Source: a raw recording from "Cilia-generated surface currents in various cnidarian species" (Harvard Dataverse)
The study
The authors applied fluorescent beads to live cnidarians of many groups (corals, anemones, octocorals, hydrozoans, jellyfish and others) and filmed them to trace any water movement along the body surface. There are usually three specimens or colonies per species, with no recorded treatments or controls.

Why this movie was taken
It is one recording of that survey, specimen 1 of the sea anemone Exaiptasia diaphana, a solitary polyp with tentacles around an oral disc (general body plan; no structure is labelled and orientation is unknown). A concentrated suspension of 63-75 µm beads was applied at an unrecorded time. Beads are bright dots, clumps or clouds, or discs when out of focus. Cilia are not labelled and no tissue stain is recorded. Single view, magnified colour video under red fluorescence lighting, about 21 µm per pixel (inferred). The excerpt has 300 frames, 0.1335 s apart, from 18.0 to 57.9 s of a 139 s video, with one frame in 4 kept and the image shrunk. Beads can also move by sinking, leftover flow or the animal's own movements, and can stick in mucus; whole-view shifts and focus or brightness changes can come from the camera or operator.

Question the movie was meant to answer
Do beads move along the surface of this animal, and if so, where, in what direction and how fast?

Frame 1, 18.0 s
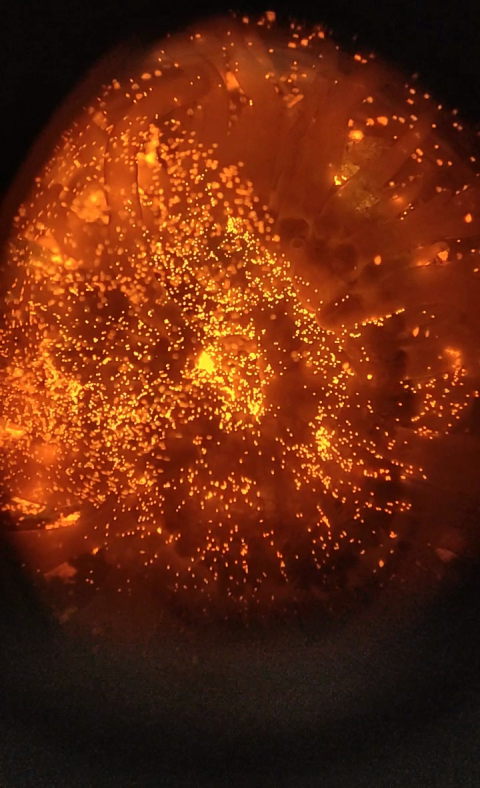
The animal is a solitary *Exaiptasia* polyp, a two-layered sac of epidermis and gastrodermis separated by mesoglea, with tentacles around an oral disc and a central slit-like mouth leading into the pharynx. In sea anemones generally, epidermal cells carry cilia and gland cells secrete mucus. Beating cilia can carry water, mucus and trapped particles over the disc and tentacles, helping with feeding, cleaning and gas exchange, while ciliated grooves in the pharynx (siphonoglyphs) drive water inward. Muscles can also bend tentacles or lift the disc, moving particles without any ciliary flow. The beads test whether this surface transports material, and whether it goes toward the mouth, outward along the tentacles, or nowhere.

The polyp appears expanded, probably seen from its oral side, since smooth, tapering folds that look like tentacles radiate around a broad central area. Beads already lie across much of this surface, unevenly: a dense clump and surrounding scatter sit near the centre, possibly around the mouth, while some neighbouring tissue is nearly bare. Mucus may be holding the clumps together, but uneven application would look the same. Sharp and blurred beads show that they lie at different heights, on relief or still suspended. One frame cannot reveal transport, so this is the starting distribution.

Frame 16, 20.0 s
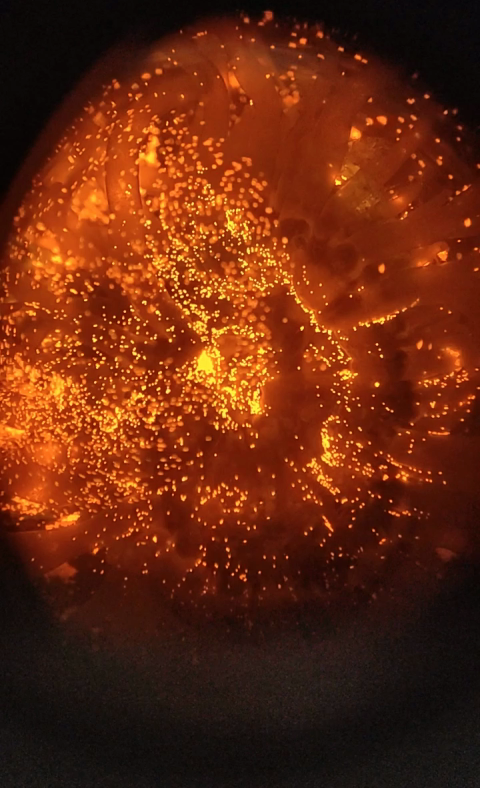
The oral surface is transporting beads, mainly outward on the better-resolved side. Beads that were scattered between the central mound and the tentacle bases leave a widening bare zone and collect into a narrow curved line. From there, a file of beads advances toward the tip along what looks like a tentacle or furrow, its leading end gaining roughly 0.3-0.4 mm in 2 s (about 0.2 mm/s). Tissue beyond the mound's lower edge also thins out.

The change builds gradually while the tentacle folds and the bright central clump stay put, so camera shift or muscle contraction explains it poorly. Ciliary beating on the disc epidermis is the likely driver, with the line perhaps marking where the current slows or turns, or a groove that catches beads. Leftover flow and settling into relief remain possible. The clump is probably bound by mucus or lodged on the mound; I see no clear inward delivery to a mouth.

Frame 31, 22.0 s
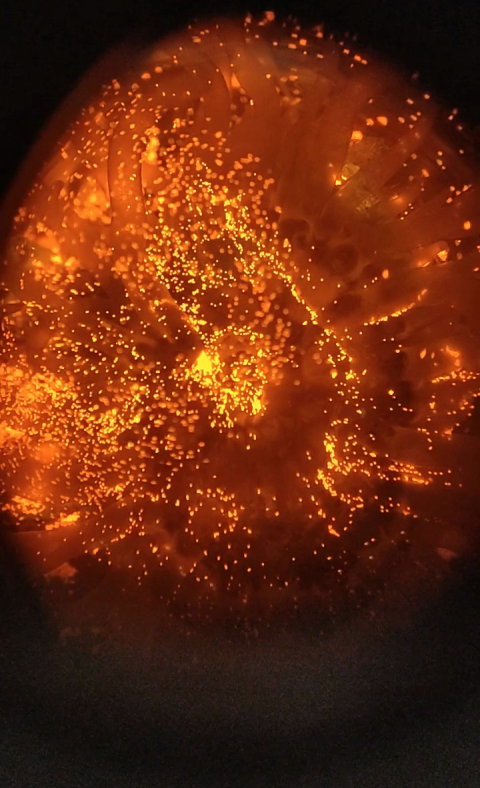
The disc keeps sweeping beads outward, and transport now looks more nearly radial. The file on the tentacle or furrow moves another 0.35-0.4 mm toward the tip, holding about 0.2 mm/s, and its trailing end leaves the tentacle base. Lower on the same side, beads leave the clusters at the disc margin and string out into radial rows between the tentacles. On the opposite side, the dense field also shifts outward, but more slowly.

Diverging directions over still tentacle folds favour ciliary beating over a one-way cross current or muscle twitches. They do not exclude the applied suspension still spreading from the centre, or beads sliding down a domed disc. The pace is also not steady everywhere: typical speed on the opposite side has fallen from about 0.11 to 0.08 mm/s, while the better-resolved side holds 0.15 mm/s. The curved line loosens at its lower end as beads pass beyond it, so it is probably a slow zone or groove rather than a barrier. Blurred beads spread off the central mound at about 0.1 mm/s; they lie at another height, so sinking or rolling downslope could contribute. The central clump stays put, probably held by mucus, and none visibly enters a mouth.

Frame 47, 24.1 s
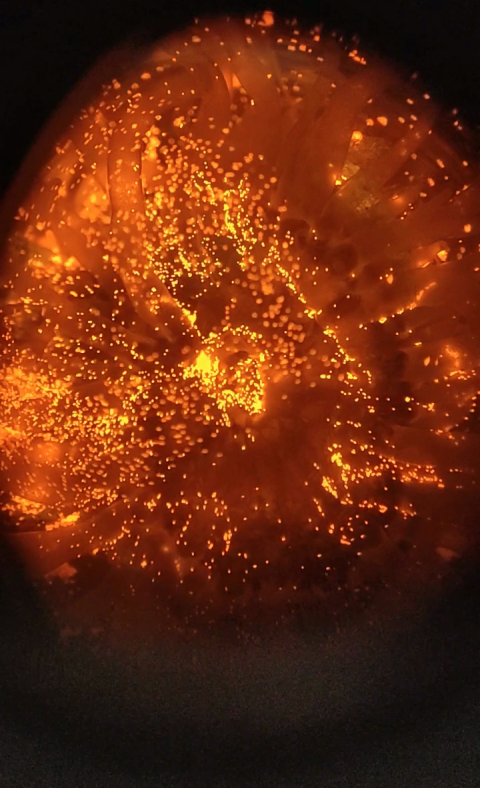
The disc is still clearing beads outward, and where they go now appears to follow its relief. On the tentacle or furrow, the leading beads slow to about 0.12 mm/s while those behind them keep nearly 0.2 mm/s. Clusters at the disc margin on the same side shift outward by 0.3-0.4 mm, feeding the rows between tentacle bases. Below the mound, the bare zone widens and some beads line up in short radial strings, as if neighbouring ridges and grooves were channelling the flow. Persistent movement in several directions over stationary folds still fits ciliary beating, although typical speeds have slipped by a tenth or more around most of the disc, so a fading push from the bead application may contribute.

The central mound behaves differently. Its main clump remains in place, and beads along its far edge look more tightly packed, probably held in mucus or lodged against a lip. A second small clump builds along a fold leading to the mound, yet I cannot follow it inward, so local trapping is more likely than feeding transport. No bead visibly enters a mouth.

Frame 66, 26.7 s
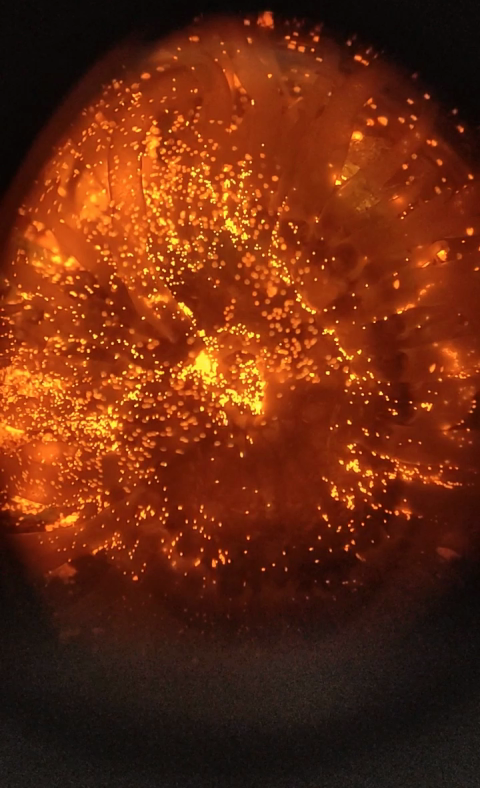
The disc keeps clearing itself outward on its better-resolved and lower sides, while on the far side the flow turns. Beads that crossed mid-disc as a scattered band have moved about 0.5 mm further out in 2.6 s, near the earlier 0.2 mm/s, so the bare zone below the mound reaches nearly to the disc margin. Clusters at the tentacle bases on the better-resolved side advance about 0.4 mm and loosen, and the lowest row lengthens outward between tentacles. Transport on the tentacle or furrow is less uniform: its file loses beads at the base and its leading end slows, perhaps catching in mucus.

Between the mound and the far side's dense field, loose and often blurred beads stop moving outward. Most now drift sideways around the mound at about 0.06 mm/s. Cilia pointing outward would not produce that directly, so these beads probably ride higher, in water that is circulating above the surface or still settling after the application.

The main clump remains on the mound, probably stuck, while the smaller clump on the nearby fold slips about 0.1 mm away from it. That further weakens feeding transport as an explanation; no bead visibly enters a mouth.

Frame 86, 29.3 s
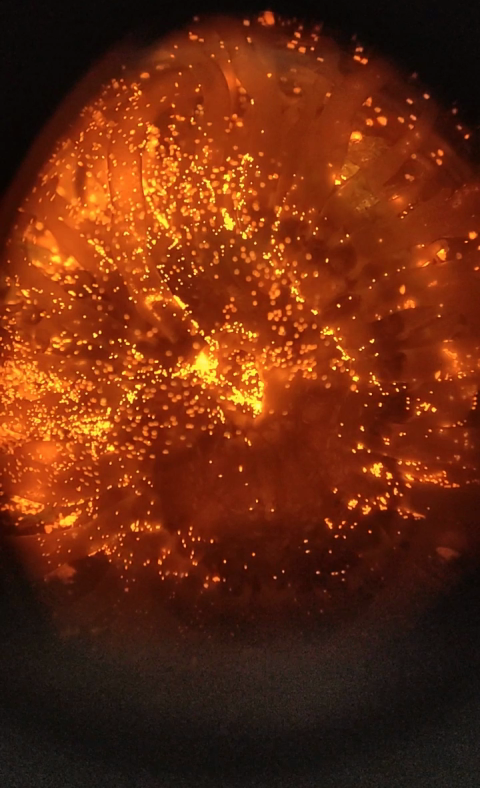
The disc keeps sweeping beads outward near its surface, but some loose beads now travel the other way. A lone bead just below the mound creeps about 0.3 mm in 2.6 s (roughly 0.12 mm/s), while clusters near the tentacle bases on the better-resolved side travel 0.5-0.6 mm (about 0.2 mm/s). Ciliary flow may be weaker near the mound, or the lone bead may ride at a different height or drag in mucus. The motion is smooth over nearly still tissue, which argues against muscle twitches.

Between the lower margin and that better-resolved side, several sparse beads come in from the dim periphery and drift toward the mound at about 0.1 mm/s, alongside others still leaving. Blurred beads beside the mound, which had been spreading outward, come to a halt. Opposed directions in one sector suggest two layers: an outward sweep at the surface and slower water above it that returns.

On the far side, beads gather into narrow rows along tentacle edges, probably following grooves. The file on the tentacle or furrow has largely dispersed. The small clump slips another 0.1-0.2 mm away from the mound. The main clump and the lower stretch of the curved line barely move, consistent with trapping in mucus or relief. No bead visibly enters a mouth.

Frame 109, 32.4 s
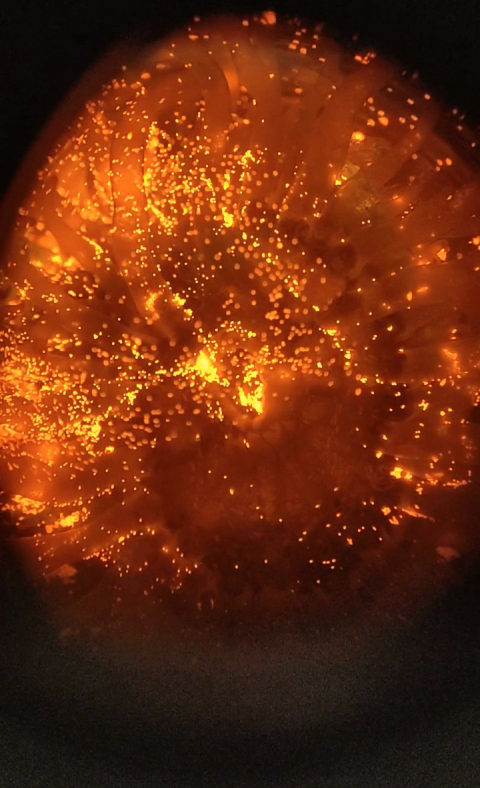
The disc's outward sweep continues, while blurred beads above it begin to return toward the mouth region. The lone bead below the mound, which crept at about 0.12 mm/s, moves roughly 0.6 mm in 3.1 s (nearly 0.2 mm/s) as it gets further from the mound. That fits a current, probably ciliary, that strengthens away from the mouth region, although sinking closer to the cilia could also speed it up.

Blurred beads on the better-resolved flank of the mound reverse and drift back toward it at about 0.045 mm/s, and the sparse beads that entered from the lower periphery keep coming inward at nearly 0.1 mm/s. Water leaving along the disc surface must be replaced, so a return flow above it could carry them; drift of the whole water body could look the same.

At the margin, the large cluster on the better-resolved side gains about 0.5 mm, mostly early, and then slows near a tentacle base, probably catching on relief or mucus. Looser beads beside it spread on outward between tentacles.

On the mound, the main clump condenses: the bridge between its two halves thins and the outer half draws into a compact wedge. Mucus may be gathering the beads, or they may be slipping into a fold or the mouth slit. I cannot see beads disappear inward, so ingestion remains unproven.

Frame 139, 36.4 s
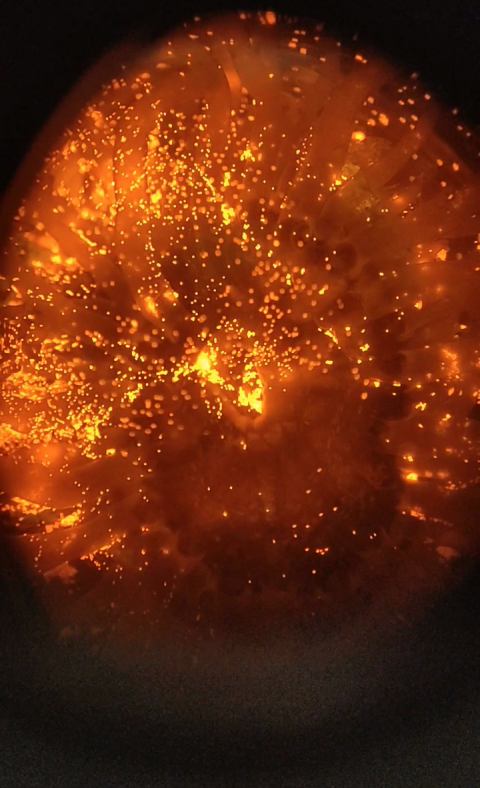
The disc keeps clearing itself along its lower margin, but its central region is now receiving beads from above. Beside the mound, blurred beads drift back toward it at about 0.045 mm/s and many become sharp, while stuck beads nearby keep their focus. They are therefore probably coming down onto the tissue, by sinking or in water drawn down to replace the outward surface flow. In other hexacorals, ciliary flow rises to the mouth, spreads sideways to the tentacles and can form vortices (PMC13319206), so recirculation is plausible here, with a different form. Sparse beads in the lower sector also keep moving inward at 0.07 mm/s.

Many other beads still leave in 4 s, passing between the lower tentacle bases. On the far side the dense field loosens with no net outward drift, and some beads form a single file along a tentacle or groove. The lone bead covers about 0.3 mm in roughly 1.5 s, then slows below 0.1 mm/s while still mid-disc, so mucus drag or patchy flow modifies any simple speed gradient. The large marginal cluster creeps 0.3 mm (about 0.07 mm/s) along its tentacle base.

The compact wedge on the mound persists without visibly shrinking, and a bead just below it barely moves. That favours mucus trapping over swallowing.

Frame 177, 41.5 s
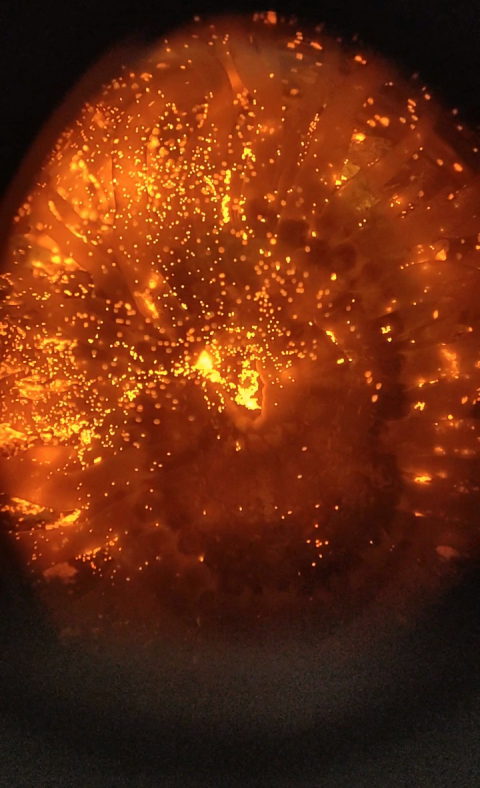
The disc is still carrying beads outward, but more slowly and unevenly, and some loose beads keep moving inward. The lone bead that had slowed below the mound speeds up again, crossing about 1.1 mm to the lower tentacle bases at 0.2 mm/s, so its earlier slowing was temporary drag or a weak patch of flow. In the sector above the mound, toward the bare tentacle bases, a small clump moves about 0.6 mm in 5.1 s (roughly 0.12 mm/s). By contrast, the sparse cluster near the lower margin edges toward the mound at 0.04-0.06 mm/s, and more of the once-blurred beads beside the mound come into focus while creeping back toward it. Outward surface flow beneath slowly returning, descending water would explain both.

On the far side, an angled cluster stretches into a narrow radial strand, as if a groove were drawing it out. The large marginal cluster creeps on at about 0.04 mm/s.

The wedge on the mound becomes more ragged and pulls back from a curved rim, probably the mouth lip, leaving a dark gap. Mucus may be drawing the beads together, or the lip may be opening; no bead is seen entering.

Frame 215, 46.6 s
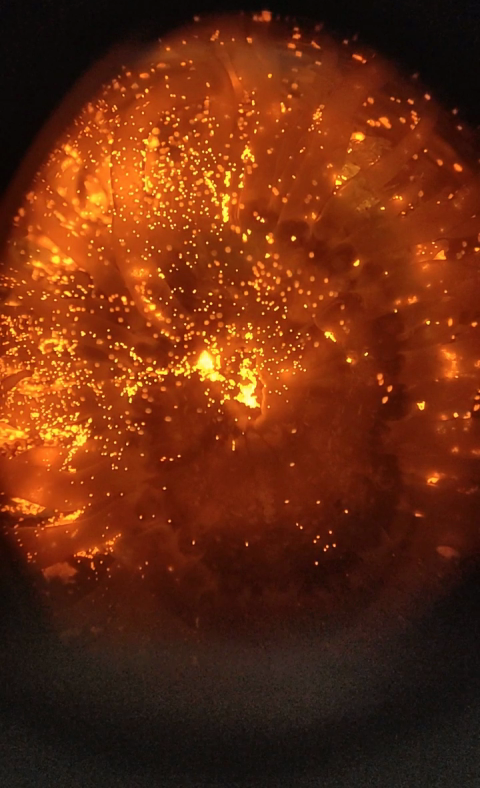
The disc is still carrying beads outward, though speed depends strongly on place. In the sector above the mound, the small clump heading for the bare tentacle bases covers another 0.6 mm in 5.1 s, about the same average as before. It starts slowly, then speeds up and veers sideways along the bases, while another bead nearly stalls at a base. Patchy ciliary flow deflected by tentacle relief probably explains these differences. Near the lower margin, the sparse cluster that had been drifting toward the mound stalls and begins to turn outward. A bead sinking out of a slow return flow into the outward surface layer would behave like this, but a change in the surrounding water would too.

On the better-resolved side, marginal clusters creep only about 0.05 mm/s. On the far side, the radial strand holds still beside a second, slanting branch that was already there, so the Y they form marks lodged material, probably in converging grooves or mucus.

On the fold beside the mound, beads spread out along an outline that was already visible, which needs no tentacle movement. The main clump tightens at its lower end but remains in place, and I see no bead enter a mouth.

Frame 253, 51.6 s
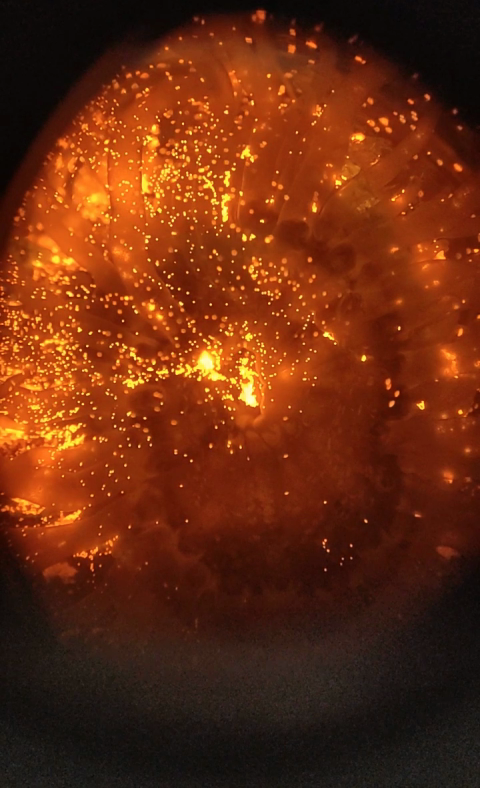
The disc is still carrying beads outward, and tentacle relief increasingly decides where they collect. Above the mound, the leading bead clump stops tracking sideways and turns outward between two tentacle bases, gaining roughly 0.8 mm in 5 s (about 0.17 mm/s). Sparse beads near the lower margin, which had come inward and stalled, now drift obliquely outward at around 0.1 mm/s, so the outward flow has captured them. Meanwhile, one clump near the mound stays fixed and marginal beads nearby creep only 0.04-0.07 mm/s. Most beads on the disc now move slower than 0.03 mm/s, so the sweep persists in places rather than everywhere. Patchy ciliary flow plus mucus drag is the likeliest reason for such different speeds over still tissue, although fading flow from the bead application could also leave this pattern.

On the far side, loose beads pack into a compact stripe against a tentacle edge, while the Y-shaped strand holds its place, probably in a groove or mucus.

The fold beside the mound keeps its outline, and a blurred patch on it slides away from the mound at about 0.1 mm/s. The main clump persists, with no visible swallowing.

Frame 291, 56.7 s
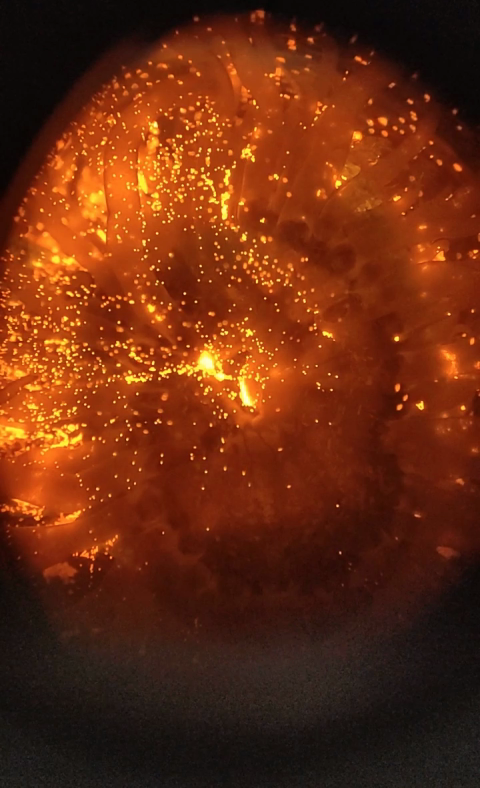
The mound is now rearranging its trapped material while the disc keeps sweeping loose beads outward. The outer half of the main clump narrows step by step from a ragged wedge to a thin streak inside the apparent lip, losing about a fifth of its visible area, while the brighter inner half stays put. Beads may be slipping into a fold or the mouth slit, a lip may be closing over them, or mucus may be drawing them together. I cannot follow a bead inward, but this loss of visible area makes my earlier preference for trapping over swallowing less secure.

Just below the mound, sparse beads spread away at about 0.07-0.13 mm/s. Some left the mound's lower edge, and others crossed in from the far side's dense field, so the cleared tissue is being restocked from two sources. One clump covers 0.8 mm toward the tentacle bases at a steady 0.16 mm/s, while a nearby pair gains only about 0.2 mm. The lower marginal group speeds up to roughly 0.13 mm/s outward and dims, probably leaving focus. The Y-shaped strand remains lodged, so outward transport, probably ciliary, and local retention continue side by side.

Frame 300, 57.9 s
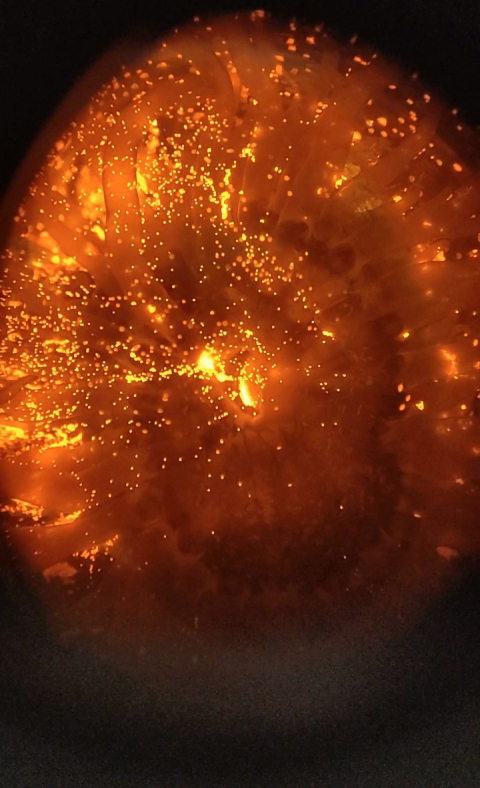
The disc is still sweeping some loose beads away from the mouth region at the end of the excerpt, nearly 40 s after it began, over tentacle folds that hold still. Just below the mound, a few sparse beads move about 0.2 mm outward in 1.2 s (roughly 0.17 mm/s), while others nearer the lower margin manage 0.09-0.15 mm/s. The clump crossing toward the tentacle bases keeps its 0.17 mm/s, yet a bead cluster close to its path does not move. More than half of all beads are now nearly stationary, and the far side's crowded field shows no net drift. Diverging transport that outlasts this general slowing fits patchy ciliary beating plus mucus or groove trapping, though without a control, sinking and residual flow cannot be excluded.

The main clump and its thin outer streak look unchanged, as does the Y-shaped strand, so the narrowing seen earlier has at least paused, which gives no further support for swallowing. In some other anemones, outward disc currents clear debris; these inert beads are probably being treated likewise, rather than as food.

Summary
The oral disc of this *Exaiptasia* polyp appears to act as a self-cleaning surface. Epidermal cilia probably drive water and mucus outward from the central mound, while tentacle relief and sticky mucus decide where beads slow or collect. At 18.0 s beads covered much of the disc. By 20-24 s they were leaving in several directions, at up to about 0.2 mm/s, gathering into lines and radial rows between tentacle bases over nearly still tissue. By 26.7-32.4 s the sector below the mound was largely bare. From about 24 to 43 s a second motion appeared: loose beads on the far side turned sideways, blurred beads beside the mound reversed toward it and came into focus, and sparse beads in the lower sector drifted inward at 0.05-0.1 mm/s. Those lower beads then stalled, turned and left outward at about 0.13 mm/s. A return flow over an outward surface current would fit, as would unsettled water. Meanwhile the typical bead slowed about fourfold, from 0.10 to 0.025 mm/s. The main clump stayed on the mound throughout. Its outer half condensed by 32.4 s and narrowed to a streak by about 56.7 s, through mucus gathering, a closing fold or possibly entry into the mouth.

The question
Partly answered. Beads do move along the oral surface, mainly outward from the central mound toward the tentacle bases, then between or along the tentacles. Loose beads travelled at 0.1-0.2 mm/s, slowed ones at 0.04-0.07 mm/s, and a growing share stayed fixed. A minority moved inward between about 27 and 43 s. The 18.0, 24.1 and 32.4 s frames show the clearing best; 36.4-51.6 s show the inward drift and its reversal. No bead was clearly seen entering a mouth. Diverging, lasting motion over still tissue favours ciliary transport, but overall slowing leaves room for flow left from the application: that flow, or sliding down a domed disc, would also diverge. The other two specimens likewise show early outward spreading that slows, followed by beads streaming back across the disc. Cilia are invisible and there is no inert control. Speeds are approximate because the scale is inferred and beads lie at different heights.

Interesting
1. Clearing is uneven: the sector below the mound empties by 32.4 s, whereas the opposite side remains crowded at 57.9 s and has had no net outward drift since about 32 s. This could reflect regional ciliary activity, tilt or bead loading. The pattern is clear, its cause is not. Apply equal bead doses, rotate the animal and map ciliary beating.

2. Beads beside the mound sharpen as they drift back toward it between about 30 and 43 s, and a lower group comes in, stalls and leaves again. The disc may set up a recirculating cell that brings water down to the mouth region and sends it out along the surface. I am confident in the reversal, not in its driver. Film from the side, and repeat over a polyp with its cilia stopped.

3. Sparse beads reappear below the mound between 46.6 and 57.9 s, in tissue already cleared. A few start at the mound's lower edge and several cross from the neighbouring dense field, so both sources contribute. I have low confidence that the mound's release is linked to the narrowing of its outer clump. Track individual beads at higher magnification from the side, comparing inert beads with food-coated ones to test release against swallowing.

